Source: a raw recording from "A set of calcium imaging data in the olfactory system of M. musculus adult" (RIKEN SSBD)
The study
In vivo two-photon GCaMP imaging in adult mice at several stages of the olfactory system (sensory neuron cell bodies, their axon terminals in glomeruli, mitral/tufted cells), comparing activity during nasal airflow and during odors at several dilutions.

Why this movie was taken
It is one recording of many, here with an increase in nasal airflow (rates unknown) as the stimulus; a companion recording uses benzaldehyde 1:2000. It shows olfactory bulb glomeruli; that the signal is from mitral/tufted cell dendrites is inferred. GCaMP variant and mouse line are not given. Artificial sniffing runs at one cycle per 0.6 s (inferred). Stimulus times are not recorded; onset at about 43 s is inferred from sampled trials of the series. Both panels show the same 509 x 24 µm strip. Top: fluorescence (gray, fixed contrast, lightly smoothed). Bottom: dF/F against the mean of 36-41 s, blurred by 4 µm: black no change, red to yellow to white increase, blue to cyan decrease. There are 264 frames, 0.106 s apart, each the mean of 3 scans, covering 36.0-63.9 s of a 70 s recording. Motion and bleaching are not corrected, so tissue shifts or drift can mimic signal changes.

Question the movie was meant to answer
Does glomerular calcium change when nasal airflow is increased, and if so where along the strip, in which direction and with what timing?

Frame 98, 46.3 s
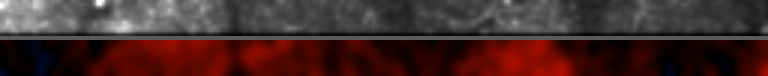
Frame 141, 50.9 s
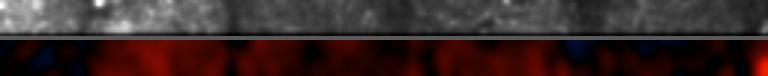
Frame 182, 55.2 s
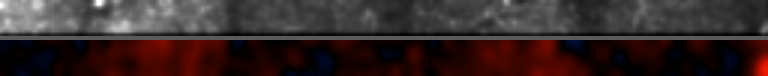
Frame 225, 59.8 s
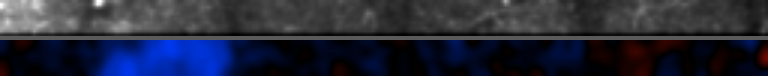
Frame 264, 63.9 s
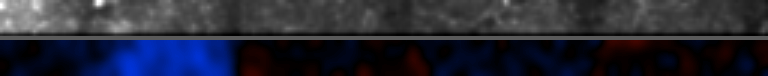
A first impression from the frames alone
Fast fade of the increase but very slow recovery from the undershoot. Calcium jumps at about 43.6 s and most of the raised mean is gone within a few seconds (about 2.5 s time constant in earlier notes). After the abrupt drop at about 56.0 s, calcium is still well below baseline 8 s later, recovering by a little under 1% per second. The kymograph shows a short raised block and a long lowered block. A single linear adaptation step would relax equally fast after both transitions, so this asymmetry suggests two processes, for example fast adaptation or presynaptic inhibition on the rise and a slower, activity-built suppression (terminal GABA-B inhibition, transmitter depletion, afterhyperpolarization) revealed at the drop. The mechanism is a guess, and a lasting focus shift at the second transition is the main alternative.

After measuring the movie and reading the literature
Airflow response fades, then stays below baseline
In one patch of a mouse's smell centre, in one recording, calcium rose and faded within seconds when nasal airflow was thought to increase, then dropped about 12 seconds later and was still below its starting level 8 seconds on; the recording ends too soon to tell slow recovery from a lower airflow.

First, what is missing. The claim of a slower recovery needs repeated airflow trials, a flow record, the last 6 s of the recording and a calcium-insensitive marker; none was available. The one model test that could be run went against it: equal time constants of 2.7 s in both directions, with the signal settling at a lower level (-0.15), fit nearly as well as separate constants of 2.65 and 15.5 s (AIC -372.3 versus -375.2).

What is seen is still clear. A glomerular region that already pulses with each 0.6 s artificial sniff rises by a third at about 43.6 s and fades to near baseline by 55 s. Between 55.5 and 56.5 s it falls to -0.23 and is still at about -0.15 when the excerpt ends. In matched windows 77% of the rise is lost but 39% of the undershoot recovers, and this holds across halves of the region and normalisations.

It is probably calcium. There is no lateral jump, static neighbours change little, and the undershoot map follows pre-step sniff-locked activity (r=-0.96). A focus change is not fully excluded: contrast dips by about 5%, a static spot dims 3% late, and a static background of 39% could explain why sniff amplitude falls more than the mean.

The large undershoot appears in 1 of 3 step-responding regions. One neighbour dips by 0.04 and is near zero by about 60 s; the other stays slightly low. These have little resting rhythm to lose, which may explain the difference (inference). The same region shows no undershoot in the odor movie, where it was only weakly excited; another region there stays 0.11 low after strong odor excitation, but was drifting low before offset.

Two processes are therefore not shown. One adaptation whose speed depends on activity, followed by a lower flow, fits as well as two rates. Symmetric return to the starting state is rejected, but whether flow returned is unknown. GABA-B, transmitter depletion and afterhyperpolarization are untested.

Could processing have produced it? Averaging three scans, smoothing and 8-bit display cannot create an abrupt, region-limited fall seen in both panels. The unsubtracted detector offset and the display curve can alter sizes and percentages. The excerpt ending at 63.9 s of 70 s is what leaves the recovery undefined.

The nearest known result is inverted glomerular activity lasting seconds after odor offset in mitral/tufted dendrites (PMC13066794). What remains is one airflow example. The likely source paper could not be read.

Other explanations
(1) FLOW BELOW ITS STARTING RATE OR RETURNING SLOWLY. For: the same-time-constant and single-adaptation fits above; lower sniff amplitude after the drop; no flow record. Against: nothing decisive. Sniff period is unchanged (0.60 s), but that does not measure flow. Sniff phase cannot help: its drift depends on the assumed period in the third decimal, and the odor movie shows similar drift. About 0.4.
(2) FOCUS OR TISSUE SHIFT. For: no z record; glomerulus contrast falls to 0.94-0.95; the static spot falls 3% late; and the unequal fall of mean (22%) and sniff amplitude (35%) would become equal if 39% of the signal were static background (25% late), so that earlier argument is weak. Against: no lateral jump, restriction to the sniff-locked region, flat neighbours, gradual partial recovery. About 0.06.
(3) BLEACHING OR DRIFT. Against: abrupt fall, upward recovery, persistence after normalising. A pre-step drift of -0.5%/s adds error to all rates. About 0.01.
(4) INDICATOR NONLINEARITY. Can distort sizes; a tail lasting many seconds is unlikely because 0.6 s cycles are resolved. About 0.01.
(5) SPONTANEOUS CHANGE in a single trial. About 0.03.

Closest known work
NEAREST: PMC13066794 (opened, passages): two-photon imaging of mouse mitral/tufted dendrites in glomeruli; after odor offset, activity inverts through suppression of ON-responding units and persists for several seconds. Same: compartment (inferred here), sign reversal at offset, duration. Differs: odors, population analysis, repeated trials. Left as new: one example with airflow instead of odor; nothing about rates is established.
PMC4585128 (opened, passages): responses stay reduced for minutes after 30 s of odor, attributed to peripheral adaptation; test pulses, not a baseline undershoot.
PMC13116878 (opened, passages): glomerular resting calcium depends partly on nasal airflow; 40-80 min nostril plug, no step dynamics.
PMC3027679 (opened, passages): nasal flow rate modifies rat mitral/tufted activity; no such undershoot in the passages read.
PMC6397952 (opened, passages): cells signal odor increments or decrements on the single-sniff scale.
PMC8474650 and PMC8059884 (opened, passages): bulbar adaptation; mitral/tufted suppression often accompanies reduced glutamate input.
PMC11449909 (opened, passages): moth sensory neurons adapt at two time scales with offset inhibition.
PMC8691435 (opened, passages): bee glomeruli respond to airflow and rarely attenuate over 6 s.

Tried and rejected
My own first reading, that unequal time constants were shown, is withdrawn: equal time constants with a lasting lower level fit nearly as well. Also withdrawn: unequal scaling of mean and sniff amplitude as strong evidence against focus, and sniff phase as evidence about flow. Rejected models: symmetric linear adaptation returning to the start; activity-driven adaptation returning to the starting drive (AIC -302 within bounds, one parameter at its bound). Lateral motion, saturation, repeated frames and bleaching checked and not the cause.

